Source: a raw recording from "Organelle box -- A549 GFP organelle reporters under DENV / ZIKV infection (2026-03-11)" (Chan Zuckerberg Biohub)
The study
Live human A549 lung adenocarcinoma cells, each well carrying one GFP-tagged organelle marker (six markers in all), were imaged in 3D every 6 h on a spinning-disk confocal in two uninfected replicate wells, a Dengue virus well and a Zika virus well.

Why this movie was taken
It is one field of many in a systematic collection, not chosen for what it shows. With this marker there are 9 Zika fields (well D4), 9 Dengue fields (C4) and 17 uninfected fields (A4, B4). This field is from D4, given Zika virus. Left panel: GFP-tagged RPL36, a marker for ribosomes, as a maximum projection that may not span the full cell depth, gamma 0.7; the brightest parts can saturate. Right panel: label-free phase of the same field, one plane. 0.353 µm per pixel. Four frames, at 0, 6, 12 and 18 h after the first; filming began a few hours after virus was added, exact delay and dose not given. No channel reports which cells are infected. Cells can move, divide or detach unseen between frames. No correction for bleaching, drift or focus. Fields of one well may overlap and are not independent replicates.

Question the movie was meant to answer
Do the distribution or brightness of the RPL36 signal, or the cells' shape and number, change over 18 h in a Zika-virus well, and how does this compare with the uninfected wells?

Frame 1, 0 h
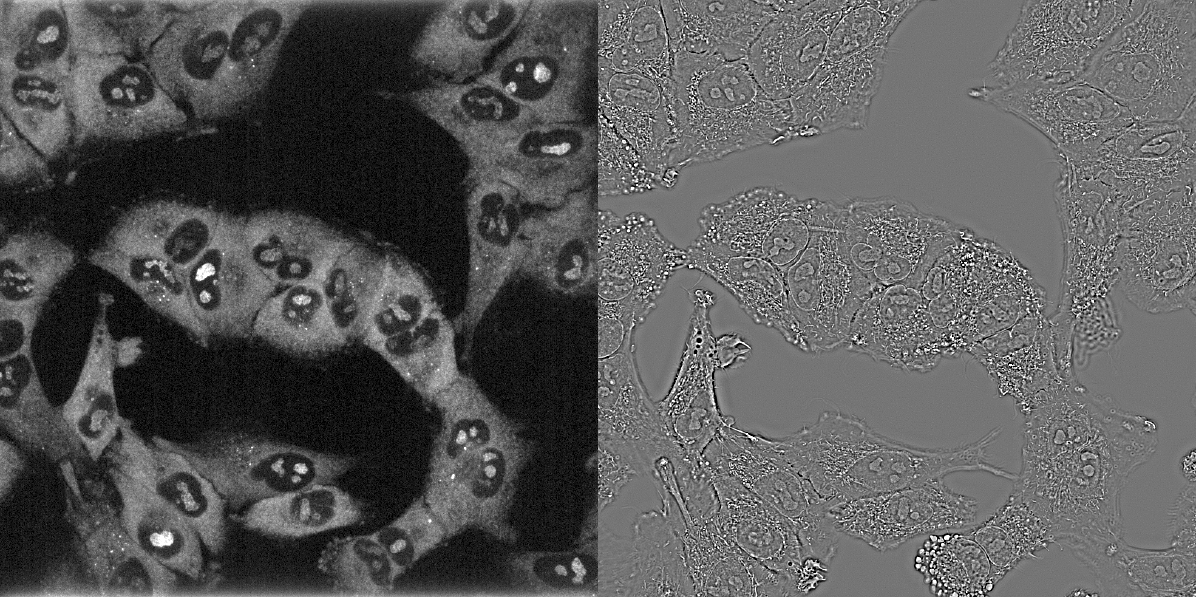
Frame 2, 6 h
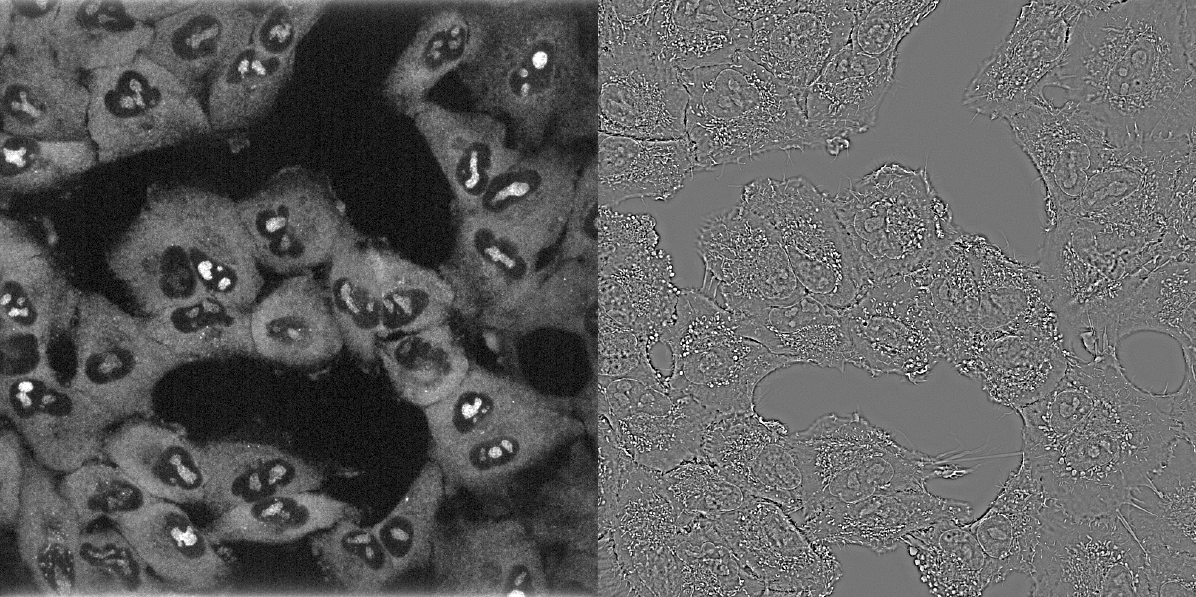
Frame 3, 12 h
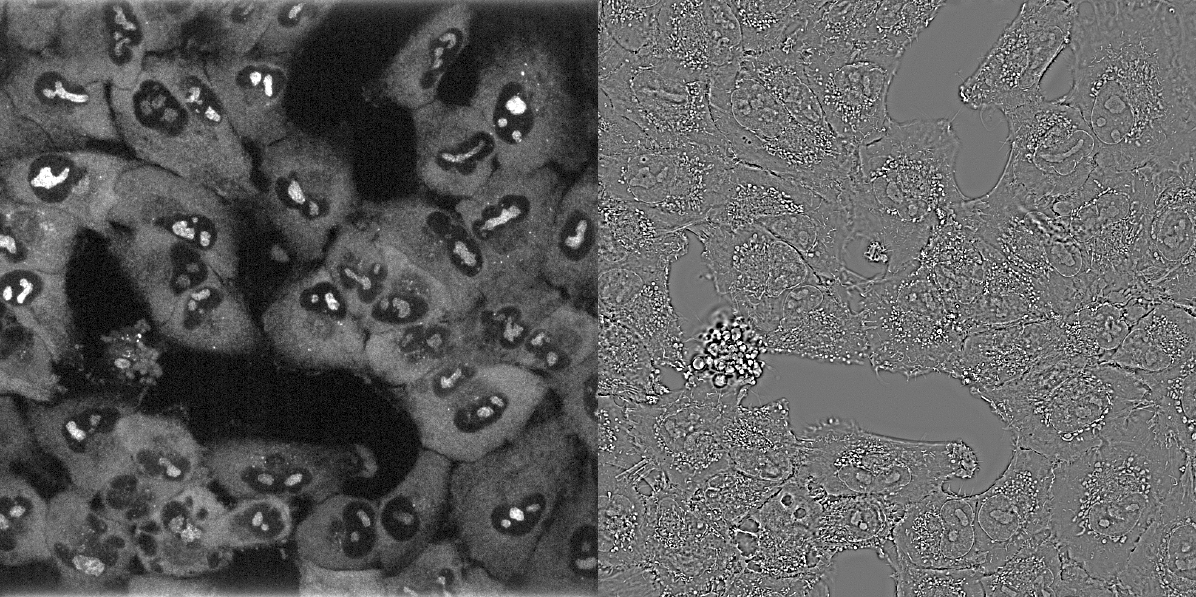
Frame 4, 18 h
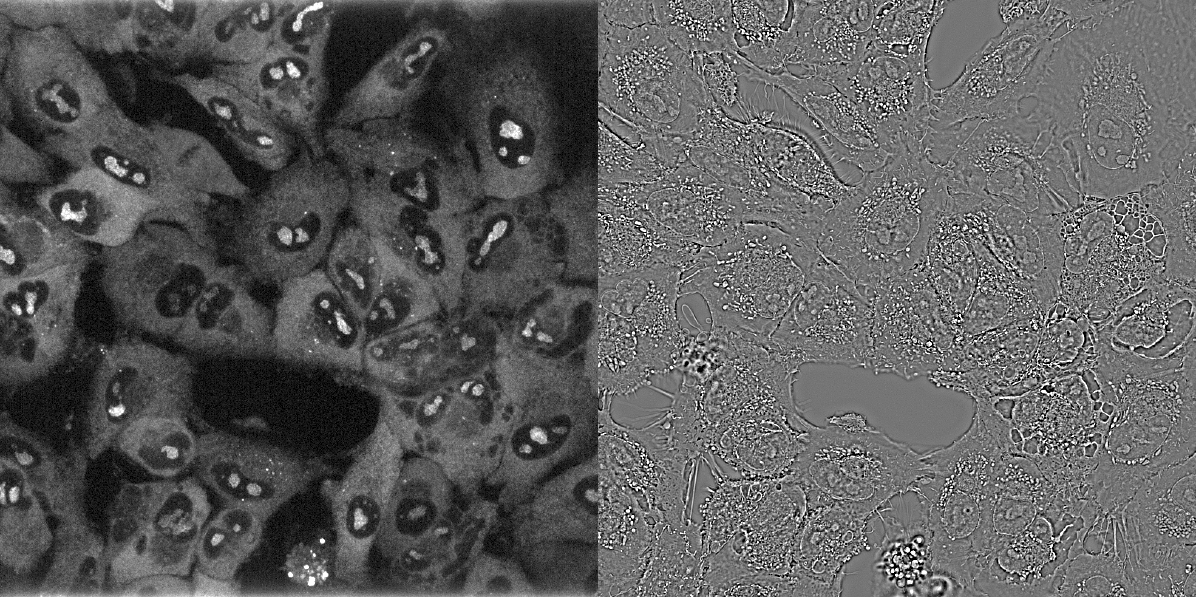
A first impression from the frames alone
Soft-edged, RPL36-poor bodies beside nuclei, distinct from the sharp vacuoles. Seen: at 12 and 18 h several unvacuolated cells have rounded grey zones touching the nucleus, with less RPL36 than cytoplasm but no nucleoli and no sharp wall; in one cell to the right of the central pair at 18 h the nucleus is crescent-shaped. Known: Zika builds juxtanuclear ER-derived replication compartments and can leave nuclei indented, while an ordinary Golgi and centrosome zone is also poor in ribosomes. Inference: some could be viral compartments, and a possible earlier stage than vacuolation. The notes record small RPL36-poor bodies in uninfected fields too, so size and frequency matter more than presence.

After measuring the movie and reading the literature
Ribosome-poor patches beside nuclei in Zika-well cells
At 18 hours, 18 of 70 scored nuclei in three fields of one Zika-virus well, against 3 of 49 in two uninfected fields, had a soft-edged patch against the nucleus with about 30% less ribosome signal than the surrounding cytoplasm; whether the virus makes these patches was not tested.

What would settle this was not available: no marker for virus, ER, Golgi or centrosome, and one Zika well. So the cause of what follows is untested.

Ribosomes normally fill the cytoplasm, so a region with little RPL36 is occupied by something else. In this field several cells at 12 and 18 h carry such a region: soft-edged, grey, against the nucleus, without nucleoli and without the dark, sharp wall of the vacuoles. With gamma undone, 20 Zika zones at 18 h hold a median 0.70 of the cytoplasmic signal; three uninfected zones hold 0.69. Depth therefore does not distinguish them, nor does phase texture. Size does not do so reliably: 88 against 48 µm2, P=0.065, with only five uninfected zones, and one of two Dengue zones was 134 µm2.

Frequency does differ. Shuffled, rotated crops scored without labels gave 18 of 70 Zika-well nuclei at 18 h, 3 of 49 uninfected and 2 of 30 Dengue; at 6 h, 4 of 51, 2 of 27 and 1 of 17. Zika against uninfected at 18 h gives Fisher P=0.007. Several things weaken it. Nuclei from one well are not independent replicates; without the main movie the comparison is 8/40 against 3/49, P=0.059; Zika against Dengue is P=0.051; an earlier blind round showed a smaller gap, 18/69 against 7/47; and I had seen unshuffled frames. An automatic detector failed to pick out visible zones and says nothing either way.

Gamma, bleaching and saturation cannot make a within-cell deficit. The maximum projection should hide rather than create one, but it may not span the cell, so ribosomes outside the imaged depth could be missed.

The likeliest reading, at about even odds, is that many of the extra zones are Zika replication compartments. Live ER imaging shows these compartments next to the nucleus, rising from 16 hours after infection; they form around the centrosome and draw in Golgi; and electron tomography, the nearest known result, shows virus-containing ER devoid of ribosomes (PMC8435300). The main rival is the ordinary Golgi and centrosome zone, enlarged by stress or crowding; equal depletion in uninfected cells favours it, while a flat uninfected frequency argues against time in culture alone. Density was not matched.

Two parts of the finding do not hold as stated. Some zone cells, including the upper-middle one, already have vacuoles at 18 h, and nothing here shows zones coming before vacuoles. Concavity was judged by eye only. The record reports no result and no source paper was found. If the zones are viral, what remains new is seeing the ribosome deficit at whole-cell scale in live cells: a modest extension. Staining for NS3 or double-stranded RNA, and the dataset's GOLGA2 wells, would be the tests.

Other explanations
1. Ordinary Golgi/centrosome zone, enlarged or more visible through stress, crowding or rounding (30%). For: 3/49 uninfected nuclei show it at 18 h with equal depletion; similar phase granules; Zika fields look crowded by 18 h. Against: uninfected frequency is flat from 6 to 18 h (2/27, 3/49). Density was not matched.
2. Well or field effect, small sample or scorer bias (about 12%). For: one Zika well; unshuffled frames were seen first; cell detection is incomplete; the first round gave a smaller gap. Against: three Zika fields agree; of 15 crops scored strong at 18 h in round one, 14 were scored strong again after rotation.
3. Nuclear lobe, micronucleus or out-of-focus neighbour (about 5% as general cause; a few cases likely, such as crops 184 and 239). Against: most zones are brighter than nucleoplasm and lack nucleoli.
4. Early or collapsed vacuoles (about 3%). Against: vacuoles are dark and sharply walled in GFP and phase.
5. Image processing. Bleaching, saturation and gamma cannot explain a within-cell ratio in unsaturated cytoplasm; above-threshold GFP falls in most movies, infected or not. Projection: a maximum projection fills gaps, so it should understate a real deficit, but because it may not span the full depth, ribosomes above or below the imaged slab could be missed; this would apply to all wells unless Zika cells are taller, which was not checked. The 6 h spacing and four frames prevent dating onset.

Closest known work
Nearest: PMC8435300 (opened, passages): EM tomography of Zika-infected glioblastoma cells; factories of deranged ER; virus-containing ER areas devoid of ribosomes; Golgi hard to see. Same: ribosome-poor viral ER. Differs: fixed, nanometre scale, no whole-cell ribosome reporter or time course. Left as new, if the zones are viral: seeing the deficit at whole-cell scale in live cells over hours.
PMC10754076 (opened, passages): live imaging of perinuclear main replication compartments; rise from 16 hpi; over 80% of infected cells at 32 hpi; Dengue too. Same: place and increase over time. Differs: ER marker, HeLa time-lapse; no ribosome hit in the passages searched.
PMC13517270 (opened, passages): Zika NS3 alone builds a compartment like the viral one; the viral one is toroidal, juxtanuclear, around the centrosome, with ER and Golgi. Differs: fixed immunofluorescence, SNB-19 cells; no ribosome imaging found in passages.
PMC8699624 (not opened; abstract opening only): toroidal Zika viroplasm organised by microtubules.
PMC5915449 (opened, passages): perinuclear Zika factory in Vero cells by EM; no ribosome statement in the passages returned.

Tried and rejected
Nuclear segmentation by thresholds was incomplete, so nucleolus-centred crops were used; nuclear concavity was therefore not measured. An automatic ring-contrast detector did not separate the conditions (fraction below 0.80 at 18 h: Zika 0.83, 1.00, 0.67; uninfected 0.71, 0.64; Dengue 0.63); it mostly picked cell edges and gaps and missed visible zones, so it is not counted as evidence either way. A check gave no output and a check did not finish. The first blind round (144 crops) mixed two times and had repeated nuclei; the second round (251 crops; six numbers on the exclusion list, debris or unreadable, fixed before unblinding, plus crop 0) replaced it but was scored by the same viewer. Phase texture does not separate Zika from control zones. Size difference not significant (P=0.065).

